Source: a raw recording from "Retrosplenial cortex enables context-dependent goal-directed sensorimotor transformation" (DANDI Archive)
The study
Thirsty head-fixed mice lick for water after a brief whisker deflection, rewarded in only one of two background noises; licking after a tone is always rewarded. The authors ask how context changes cortical activity flow from sensation to movement, using widefield imaging and local laser silencing.

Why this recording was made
One of many control sessions. Mouse PB195 is awake and carries a calcium-insensitive red protein (tdTomato, line inferred), so brightness reports blood, movement or stray light, not calcium. ChR2 is probably absent, making the blue laser a light-only control. One panel shows dF/F of left dorsal cortex through the skull: anterior right, lateral up, midline along the bottom; top right corner outside the brain. Pixels 27.8 µm; grey scale -1.9% to +5.9%. Four 5 s trials in brown noise (whisker not rewarded) are joined, so the picture jumps every 5 s. Tone at 1 s (first lick about 1.9 s, water), whisker at 6 and 11 s, no stimulus at 16 s; no lick response in the last three. The laser is on for 1 s from each time: first at x 83%, y 74%, then just off the left edge. Each frame averages five (0.1 s); no haemodynamic, motion or bleaching correction; single cells unresolved.

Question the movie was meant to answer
Without a calcium signal, does brightness change around the laser, stimuli or licking, and if so where and when?

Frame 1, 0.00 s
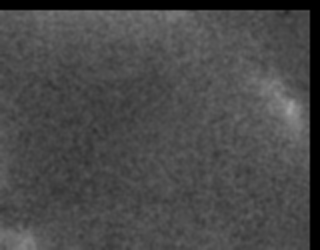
The dorsal cortex of an awake, thirsty mouse is waiting in brown noise, one second before a rewarded tone. From other work, whisker deflection first excites barrel cortex, then activity reaches frontal motor areas that drive licking, while retrosplenial cortex near the posterior midline helps context decide whether the touch leads to action. Here tdTomato glows whether or not neurons fire, so the movie cannot show that flow directly. What can change is the tissue in front of the fluorophore: active neurons and arousal dilate arterioles over about a second, and haemoglobin absorbs light, so more blood should dim the signal. Licking can shift the brain under the skull, and laser light may leak in. The first laser target is anterior and fairly medial, probably frontal motor cortex; with ChR2 probably absent, inhibitory neurons there should not be recruited.

At present most of the cortex is close to baseline and nearly uniform, with no whisker- or motor-area pattern. The anterolateral margin of the brain is brighter, as is a small patch at the posterior midline, and the posterolateral rim slightly so. As no stimulus or laser has begun, these probably reflect slight brain displacement or ongoing differences in blood volume; one frame cannot separate them.

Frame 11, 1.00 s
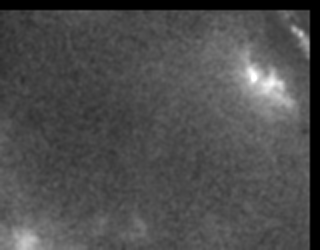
The animal's cortex shows no stimulus response here, because the main change starts before the tone. Between 0.3 and 0.5 s the anterolateral margin of the brain brightens abruptly, then partly fades but stays above its starting level. A strip beyond the brain edge brightens too, dims near 0.8 s and returns, and the posterior midline patch does much the same. A 0.1 s step shared with non-brain surface is too fast for arteriolar dilation and, without a calcium reporter, cannot be firing. Brain or face movement, or stray light, is more likely, so my earlier blood-volume option is weakened at these edges. A dark spot beside the anterior margin appears only around 0.7 s, also too brief for blood; probably something shadowed the light path.

The broad dorsal cortex stays near baseline while the posterolateral rim loses its brightness. The laser target over frontal cortex shows no spot yet, although this frame captures, at most, the laser's first 0.1 s, too early for a vascular response.

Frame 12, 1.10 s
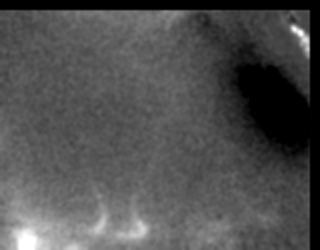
The brain most likely shifts under the skull within about 0.2 s of tone onset, perhaps as the mouse startles or readies its face and tongue, well before the first lick near 1.9 s. The anterolateral margin swings from bright to below the bottom of the scale in one 0.1 s step. Arterioles need roughly half a second or more to respond, and tdTomato cannot report firing.

Near the midline, curved, vessel-like lines brighten, probably veins draining toward the sagittal sinus. A vein pushed sideways should uncover tissue on one side and cover it on the other, yet these lines brighten without a dark edge beside them. The veins more likely hold less blood for a moment, perhaps squeezed or drained by the same movement, because a passive shift of venous blood can be this fast. The posterior midline patch also brightens sharply.

The laser target over frontal cortex, medial to the dark area, shows no distinct spot and rises by only about 0.1% against its surroundings. Leaked light would be strongest there, so it is unlikely to explain the slight brightening across the broad dorsal cortex, and it cannot explain the loss at the margin.

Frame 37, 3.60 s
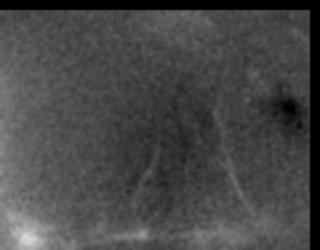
The mouse's brain probably stays displaced through much of licking and drinking, while a real vascular response builds in the cortex. The anterolateral dark area and bright midline vessel lines grow before the first lick near 1.9 s, so the movement outlasts a simple startle and may begin as the face and tongue prepare. The dark area shrinks by 2.4 s, returns by 2.6 s, nearly clears by 3.4 s and flickers back at 3.5 s, reversals too large and fast for vessel dilation.

The broad dorsal cortex follows a slower course: brightest at 1.9 s, about 1.4% above baseline, back to baseline by 2.4 s and darkest near 3.4 s, about 0.7% below it. Loss of leaked light when the laser stops at 2 s cannot explain a fall that lasts more than a second. Within the dimming, fine dark branches between the bright midline lines deepen steadily from about 2.0 s. They are probably pial arteries filling as arousal, licking and reward drive the cortex, and extra haemoglobin there would absorb tdTomato light. The bright lines persist beside them, so the draining veins probably hold less blood or carry it with less absorption at the same time.

Movement still contributes, because the cortex recovers by about 0.4% in 0.1 s at 3.6 s. The frontal laser target never shows a distinct spot.

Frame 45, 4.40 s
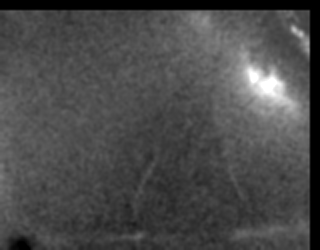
The brain is probably still being jostled as the mouse licks, drinks or moves its face, and these movements now swing back and forth rather than holding one displacement. The anterolateral margin flips from dark to bright at 3.7 s, dark again by 3.9 s, and bright from 4.0 s, strongest at 4.1 and 4.4 s. Mice generally lick several times per second, so lick cycles could drive this, but 0.1 s averages cannot establish the rhythm.

By 4.4 s the posterior midline patch has turned from bright to very dark while the anterolateral margin brightens and the midline vessel lines fade. Opposite changes at the two ends favour a slight shift or tilt under the skull over a global change in light or blood. The laser went off at 2 s and its target lies well medial to the bright patch, so it cannot explain these swings.

Mild central-to-medial dimming persists through the reversals, less distinct than at 3.6 s, so slowly clearing extra blood remains plausible but unproven.

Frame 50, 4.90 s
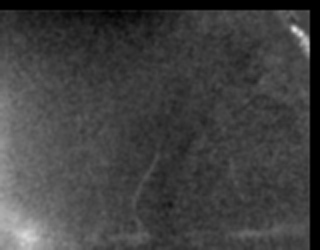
The mouse's brain probably keeps moving under the skull almost three seconds after the laser went off, but now in a different direction or posture. The posterior midline patch switches from very dark at 4.5 s to bright by 4.7 s, with a broader glow along the posterior edge, while the anterolateral margin reaches its peak. That margin then fades within 0.2 s to near baseline as the posterolateral cortex darkens. Such steps outpace arteriolar dilation, and tdTomato cannot report firing, so the lateral darkening should not be read as sensory cortex switching off.

Both ends brighten together at 4.7 s, so my simple opposite-ends tilt is too narrow; movement in several directions, or added stray light, fits better. The strip beyond the brain stays bright as the margin fades, arguing against uniform dimming of the light.

Mild central-to-medial dimming persists beside the posterior vessel line, still compatible with lingering blood. Continued licking or a postural adjustment could drive the motion, but neither is visible.

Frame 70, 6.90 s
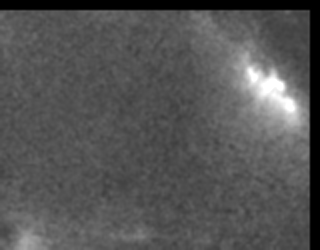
A new trial begins at 5 s with the mouse's brain already displaced: the anterolateral margin is very dark in its first frame, clears and darkens again by 5.2 s, so this pattern needs no stimulus. From 5.5 s the brain is almost still, and then the margin plunges to very dark at 6.1 s, within about 0.1 s of the 6 s whisker deflection and laser, as midline vessel lines brighten much as after the tone. Starting from rest this promptly, it looks like a brief startle or facial reaction to the whisker or light, although one trial cannot exclude coincidence.

The margin reverses by 6.3 s, loses part of its brightness at 6.5 s as a small dark spot appears beside it, and then climbs to intense brightness by 6.9 s. Face or postural movement without a lick response could do this, so my earlier emphasis on licking was too narrow. The laser now sits beyond the posterior edge, which darkens at 6.2 s, so leaked light explains neither change well.

Lateral cortex, including the expected barrel area, shows no distinct spot, as expected without a calcium reporter. The trial break prevents following the earlier central dimming to recovery.

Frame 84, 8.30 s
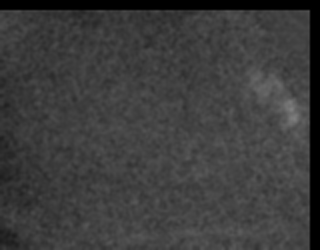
The mouse's brain probably settles back toward its resting position as a slower vascular change spreads across the dorsal cortex. The anterolateral margin stays intensely bright at 7.1 s, after the laser has ended, so leaked laser light cannot explain it. It fades sharply by 7.4 s and leaves only a faint patch from 7.6 s, with no return to the dark phase, which fits a movement ending.

The broad cortex brightens slightly at 7.3-7.4 s, especially posterolaterally, then dims over the next second to roughly baseline. The off-brain corner changes much less, so a weaker lamp is unlikely. Extra blood arriving after whisker input, arousal or movement could absorb tdTomato light on this timescale. A similar slow dimming followed the tone, so licking is probably not required, but with no touch-free comparison I cannot credit the whisker.

With the margin quiet, the posterior midline keeps a smaller beat of its own: it dips at 7.2, 7.8 and now 8.3 s, recovering partly between. Spacing of 0.5-0.6 s would suit slow breathing, which could change venous filling or rock the brain slightly with each breath; breathing was not recorded.

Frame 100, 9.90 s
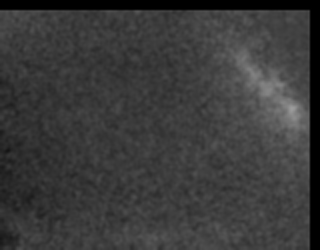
The mouse's brain probably drifts slowly into a new, mild displacement while extra blood may still be darkening much of the dorsal cortex. From 8.3 to about 8.8 s the anterolateral margin brightens again and lengthens laterally, then holds until 9.9 s without the earlier reversals. My reading that the brain was settling back to rest was therefore premature. A gradual postural change fits; a local fall in blood volume is also slow enough, but less likely in a band so closely following the brain edge.

The broad cortex is slightly brighter at 9.1 s, dimmer by 9.4 s and still dim at 9.9 s, while the off-brain corner changes little. Haemoglobin absorption could cause this, from arousal or spontaneous vasomotion as well as the whisker.

The posterior midline keeps beating, with dips at about 9.0 and 9.6 s after the one at 8.3 s, the last two reaching about 1% below baseline. A repeat every 0.6-0.7 s while the margin is steady strengthens the breathing explanation, probably through venous filling near the posterior sinuses, although slight rocking of the brain could do the same. With tdTomato, the dark moment at 9.6 s is not evidence of retrosplenial silencing.

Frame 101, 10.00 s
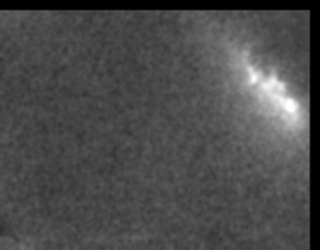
A new trial begins here, so the jump from 9.9 s is a join between separate recordings, and the mouse's cortex did not change this much in 0.1 s. The slow dimming late in the previous trial, and the dark posterior medial cortex near retrosplenial areas, therefore cannot be followed to recovery.

One second before the whisker deflection and laser, the brain already differs from its reference state. The anterolateral margin is intensely bright in a beaded band, with a weaker glow reaching into neighbouring frontal cortex, while the off-brain corner stays dim, arguing against a brighter lamp. The mouse probably holds, or is passing through, a displaced posture; one frame cannot say which. The first trial also opened with this margin bright, so the pattern needs neither touch nor laser.

The broad dorsal cortex is near baseline and nearly uniform, giving a usable starting point for any slow, blood-related dimming after the whisker.

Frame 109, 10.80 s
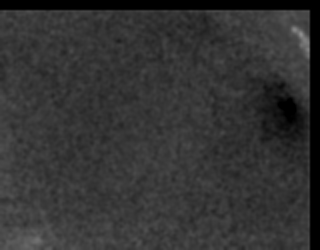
The mouse's brain probably eases out of its displaced posture and then jerks the opposite way, all before the whisker deflection and laser at 11 s. The anterolateral margin fades quickly until 10.3 s and more slowly until 10.7 s, then turns very dark within 0.1 s, far too fast for arteriolar dilation. The posterior midline dips near 10.3 s, in step with its earlier slow beat, and is mildly bright by 10.8 s. A dark margin with a brighter posterior patch is a small, partial version of the pattern seen just after the tone: here the patch gains less than 1% and the midline veins do not light up. A movement of this kind therefore needs no cue, which weakens my startle reading. A thin bright line appears beyond the brain edge at the same moment, so non-brain tissue or a shifting reflection takes part.

The broad cortex dims slightly by 10.3 s and stays there, while the off-brain corner hardly changes. Extra blood or motion could contribute. The near-baseline state at 10.0 s is therefore not a safe reference for whisker-related dimming.

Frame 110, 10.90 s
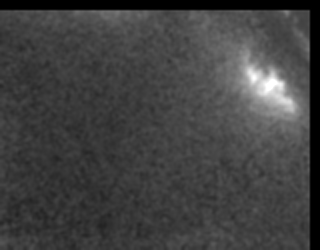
The mouse's brain probably rebounds under the skull, swinging back within 0.1 s of its last jerk and still before the whisker deflection and laser at 11 s. The anterolateral margin goes from very dark to intensely bright, while the posterior midline patch and the thin line beyond the brain edge both fade. Arterioles cannot reverse this fast, and tdTomato cannot report frontal neurons firing. Beyond the brain edge the corner brightens too, by a few tenths of a percent, but the broad cortex hardly changes, which argues against added light everywhere; some scattered glow from the bright margin may reach the corner.

The bright band reaches farther laterally than the dark area did and only partly overlaps it, so different strips of the brain's edge are probably exposed or shadowed as it moves. A face movement, postural twitch or spontaneous lick could drive this, but none is visible.

A similar dark-to-bright reversal followed the 6 s whisker deflection. Here it comes without touch, so the mouse also makes this movement spontaneously, although the 6 s one began so promptly from rest that a startle remains possible there. The coming whisker deflection will reach an already moving brain.

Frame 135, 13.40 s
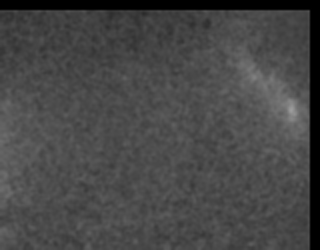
The mouse's brain probably completes its swing soon after whisker deflection and then moves less, while a slower brightening spreads through dorsal cortex. The anterolateral margin peaks around 11.3 s and largely fades by 11.7 s, with the laser still on. The movement began before touch, so the whisker need not have caused it. The lateral edge also darkens by 11.3 s, early for a large vascular response, is lowest near 11.6 s and gradually recovers.

The broad cortex is slightly dim at 11.7 s, rises through 12.2 s to a high near 12.6 s, then partly falls. Leaked laser light should have done the reverse at 12 s. Less absorbing blood, perhaps as earlier dilation reverses, could brighten tdTomato, although motion remains possible. The 6 s whisker trial also brightened before dimming, but here no clear dimming below the pre-touch level follows, so a consistent touch-evoked blood inflow is not established.

The posterior midline keeps its slow beat, dipping at about 11.2, 11.7, 12.4 and 12.9 s. Neither the whisker, the laser nor the end of the swing interrupts it, which again suits breathing better than a response to the trial.

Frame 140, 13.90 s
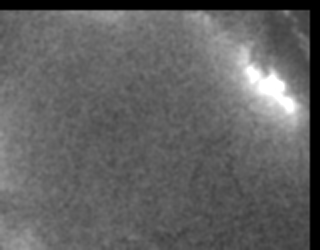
The mouse's brain probably makes a fresh movement under the skull almost three seconds after the whisker deflection and two after the laser went off, so neither is a likely direct cause. The anterolateral margin stays faint until 13.7 s, then rises to intense brightness in 0.2 s. The lateral edge starts brightening at 13.6 s and the line beyond the brain at 13.7 s. Blood vessels cannot drive such steps. The posterior midline is very dark at 13.7 s, back within 0.1 s and bright by 13.9 s. Its dip falls where the next beat of its slow rhythm is due, so it need not be the first part of the movement; the sudden brightness after it probably is part.

A similar dark-to-bright posterior swing with a peaking margin came at 4.5-4.7 s, after the rewarded tone. Its return without a lick response suggests a recurring postural or facial movement that needs no reward licking.

The broad cortex also brightens slightly from 13.4 to 13.7 s while the off-brain corner hardly changes. That onset, alongside the motion, weakens my blood-based reading of the 12.6 s brightening, since movement alone may lift the whole cortex.

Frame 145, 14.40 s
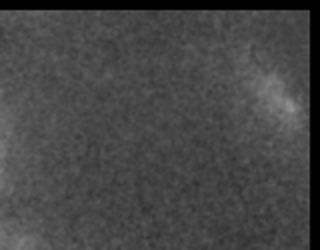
The mouse's brain probably holds its displaced position for about 0.3 s, then relaxes toward rest without the opposite jerk seen in earlier swings. The anterolateral margin stays intensely bright through 14.1 s, weakens slightly by 14.2 s, loses about half its brightness by 14.3 s and is only a faint patch by 14.4 s. The line beyond the brain edge fades over the same time. The posterior midline and nearby medial cortex are darkest at 14.2 s, half a second after their dip at 13.7 s, and recover over the next 0.2 s. That spacing matches the slow beat seen in quieter moments, so this dip is probably the next breath laid over the movement rather than an early stage of the relaxation.

The broad cortex dims mainly between 13.9 and 14.2 s, while the margin is still bright, and stays dim as the margin fades. That start is too quick for arteriolar dilation alone, so movement probably drives much of it; extra blood could help sustain it. Movement may therefore lift or lower the whole cortex, but not in step with the margin.

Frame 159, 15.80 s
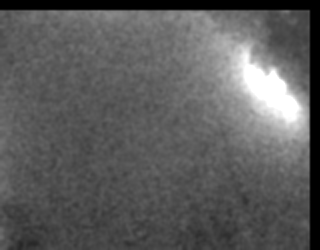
The mouse's brain probably makes another movement under the skull with no cue behind it, because this interval crosses into a new trial at 15 s and ends before the laser at 16 s; no whisker deflection will come at all. The anterolateral margin is faint from 15.1 to 15.6 s, then becomes intensely bright by 15.8 s, with a glow reaching into neighbouring frontal cortex, while the posterior midline goes from slightly bright to dark. This pairing resembles 4.4 s, after the rewarded tone, so it needs neither tone, touch nor reward. The off-brain corner stays dark, arguing against added lamp light.

The broad cortex brightens from 14.6 to 14.9 s, reversing its earlier dimming too quickly for blood alone. In the new trial it is brightest around 15.3 s and dimmer by 15.6 s, before the margin surges. Movement or spontaneous vasomotion could contribute, so similar small swings after the whisker deflections cannot be credited to touch.

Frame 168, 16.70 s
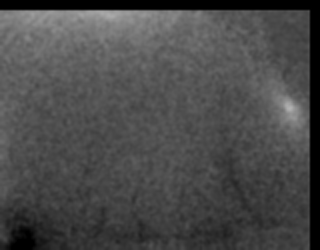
The mouse's brain probably relaxes from its anterolateral displacement, then makes a separate, brief change that lifts the whole cortex, although this trial has no whisker deflection. The anterolateral margin peaks around 15.9-16.0 s, fades from 16.1 s and is a smaller patch by 16.4 s. At 16.5 s the broad cortex brightens by about 0.6% in one 0.1 s step, from whisker cortex to the lateral edge, and loses it again by 16.7 s. That onset is too fast for vessels, so a small movement of the whole brain or a change in the light is likelier. The posterior midline recovers to near baseline by 16.1 s and is very dark by 16.7 s, a dip that continues its slow beat and is not silencing.

A thin, vessel-like line in frontal-medial cortex also darkens from about 16.4 s. It lies where a line brightened after the tone and has no bright edge beside it, so the vein more probably fills with blood than slides sideways.

The 16 s laser comes on near the margin's peak, so it cannot have started that movement. The whole-cortex step comes half a second after the laser starts, and leaked light should instead act at once and most at the posterior edge. A reaction to seeing the light remains possible, but unprompted movement suffices.

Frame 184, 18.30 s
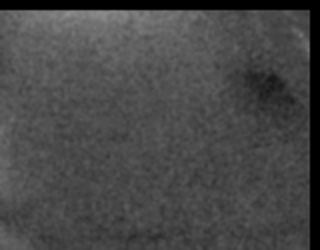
The mouse's cortex may be receiving extra blood about a second after the movement near 15.8 s, although this trial has no whisker deflection. The broad cortex dims steadily from its brief peak at 16.5 s to about 0.3% below baseline near 17.3 s, and several vessel-like lines in medial cortex darken with it while the off-brain corner changes little. These lines lie where others brightened after the tone, and they darken without a bright edge beside them, so fuller veins fit better than sliding ones. The dimming began before the laser ended at 17 s and no such fall followed the laser's end at 12 s, so lost laser light is not the main cause.

The frontal-medial line is almost gone by 17.6 s, but the more posterior ones stay dark longer, and the cortex brightens gradually through 18.3 s, a pace that suits blood draining away. The posterior midline continues its slow beat on top, with dips at 17.3 and 17.8 s.

The anterolateral margin fades gradually, then is slightly dark by 18.3 s as a thin line brightens beyond the brain edge. That repeats the 10.8 s pattern more slowly and weakly, probably a gentler version of the same uncued movement.

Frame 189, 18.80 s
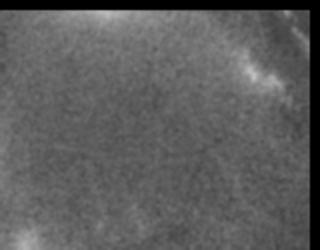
The mouse's brain probably jerks back and forth under the skull in a rapid repeated movement, with no tone or touch in this trial and the laser off since 17 s. The anterolateral margin plunges to very dark at 18.4 s, is intensely bright by 18.6 s, very dark again at 18.7 s and bright at 18.8 s. My "gentler version" of the 10.8 s movement was therefore only the start of a full one.

At both dark moments the posterior midline patch, medial vessel lines and thin line beyond the brain edge all brighten, the combination seen after the tone. One movement probably shifts all these structures, far faster than arterioles could. Spontaneous licking, chewing or a bout of face movement could drive it; 0.1 s averages might disguise a faster lick rhythm.

The broad cortex, especially laterally, also ends brighter, probably largely through motion. This signal is therefore a poor measure of blood while the mouse moves.

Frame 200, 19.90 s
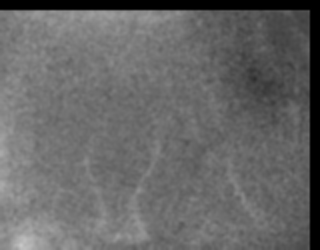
The mouse's brain probably stops jerking and holds a milder displaced position for about half a second, with no tone or touch in this trial and the laser off since 17 s. The anterolateral margin loses its bright band between 19.0 and 19.3 s and leaves a shallow dark area, deepest around 19.5 s and still visible at 19.9 s. It falls less than half a percent below baseline, far short of the dark state after the tone. The thin line beyond the brain edge fades as this state develops.

The curved midline vessel lines brighten from about 19.1 to 19.5 s and stay bright, while the broad cortex, especially laterally, brightens with them. Each line again brightens along its whole width without a dark edge, where the same lines were dark near 17.2 s. Veins that had filled have therefore probably emptied, and less blood in the surrounding cortex would brighten it too. A slow change over half a second fits this better than the preceding jerks, although movement may have squeezed the veins. The posterior patch dips at 19.7 s and returns, so it still keeps its own beat.

Overall, tdTomato brightness changes repeatedly without calcium signalling, mostly at brain edges and vessels. Some jumps follow a stimulus within 0.1 s, but similar ones need neither laser, stimulus nor licking.

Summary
In the awake mouse, tdTomato glows regardless of neuronal firing, so its brightness follows absorbing blood, brain position and light path. In GFP mice, licking and chewing move the brain against the skull and blood absorption alters brightness (PMC12119086). Three kinds of change appear here.

Fast changes at the brain's edge dominate. The anterolateral margin brightens before the tone (0.5 s), plunges dark at 1.1 s, stays mostly dark through early licking, then reverses repeatedly until 5.2 s. It plunges again from rest at 6.1 s, and similar swings come before touch at 10.8-10.9 s and without any stimulus at 15.8 and 18.4-18.8 s. Steps of 0.1 s are too fast for vessels, so brain, face or postural movement is most likely.

Slower changes cross the broad cortex. After the rewarded tone it falls from 1.4% above baseline at 1.9 s to 0.7% below at 3.4 s, while fine dark branches slowly deepen, probably arteries filling. Weaker dimming runs at 7.3-8.3 and 16.5-17.3 s, the last without whisker deflection. Midline veins brighten from 1.1 s, darken near 17.2 s and brighten again by 19.5 s, probably emptying and filling.

The posterior midline also dips every 0.5-0.8 s through much of 7-18 s, perhaps with breathing.

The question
The movie answers partly. Brightness clearly changes without a calcium signal, mainly at the anterolateral margin, posterior midline and medial veins, more weakly across the broad cortex. The largest jumps after the tone and the 6 s whisker begin within about 0.1 s of the stimulus, so a startle-like movement is plausible; yet similar ones precede touch (10.8 s) or have no stimulus (18.4 s), so neither touch nor licking is required. The longest dark state and clearest dimming span licking in the one rewarded trial. The frontal laser target rises by no more than 0.2% against its surroundings, whereas two laser targets in a jRGECO1a mouse from the same study rise by about 1.6-2.5%. The posterior edge does not brighten consistently during later lasers. A laser spot is therefore not evident, though weaker effects cannot be excluded. Four single trials, all with laser, and no motion record cannot fully separate blood, movement and light, or reveal a small average response.

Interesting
1. The brain repeatedly enters one state: dark anterolateral margin with a bright posterior midline patch and bright strip beyond the brain (1.1, 6.1, 18.4, 18.7 s, weakly at 10.8 s). One recurring movement, perhaps of jaw, face or body, could produce it. Recurrence is clear, cause uncertain. Test with face video, jaw-muscle and abdominal recordings and image registration.

2. Midline veins brighten while fine dark branches deepen and the cortex dims (2.0-3.4 s), and later veins and cortex brighten together (19.5 s). The veins change without the paired bright and dark edges of a sideways shift, so arteries may fill while veins empty. Confidence is moderate for a change in venous blood, low for the artery identity. Test by imaging labelled plasma and measuring vessel diameter, with two-wavelength reflectance.

3. The posterior midline dips about 1.6 times per second even when the margin is still. Breathing is the likely driver, although awake head-fixed mice with regular breathing averaged about 2.5 Hz (PMC6893036), and a faster heartbeat blurred by 0.1 s averaging is possible. The rhythm is fairly clear, its source is not. Test with a nasal thermocouple, heart recording and the full frame rate.

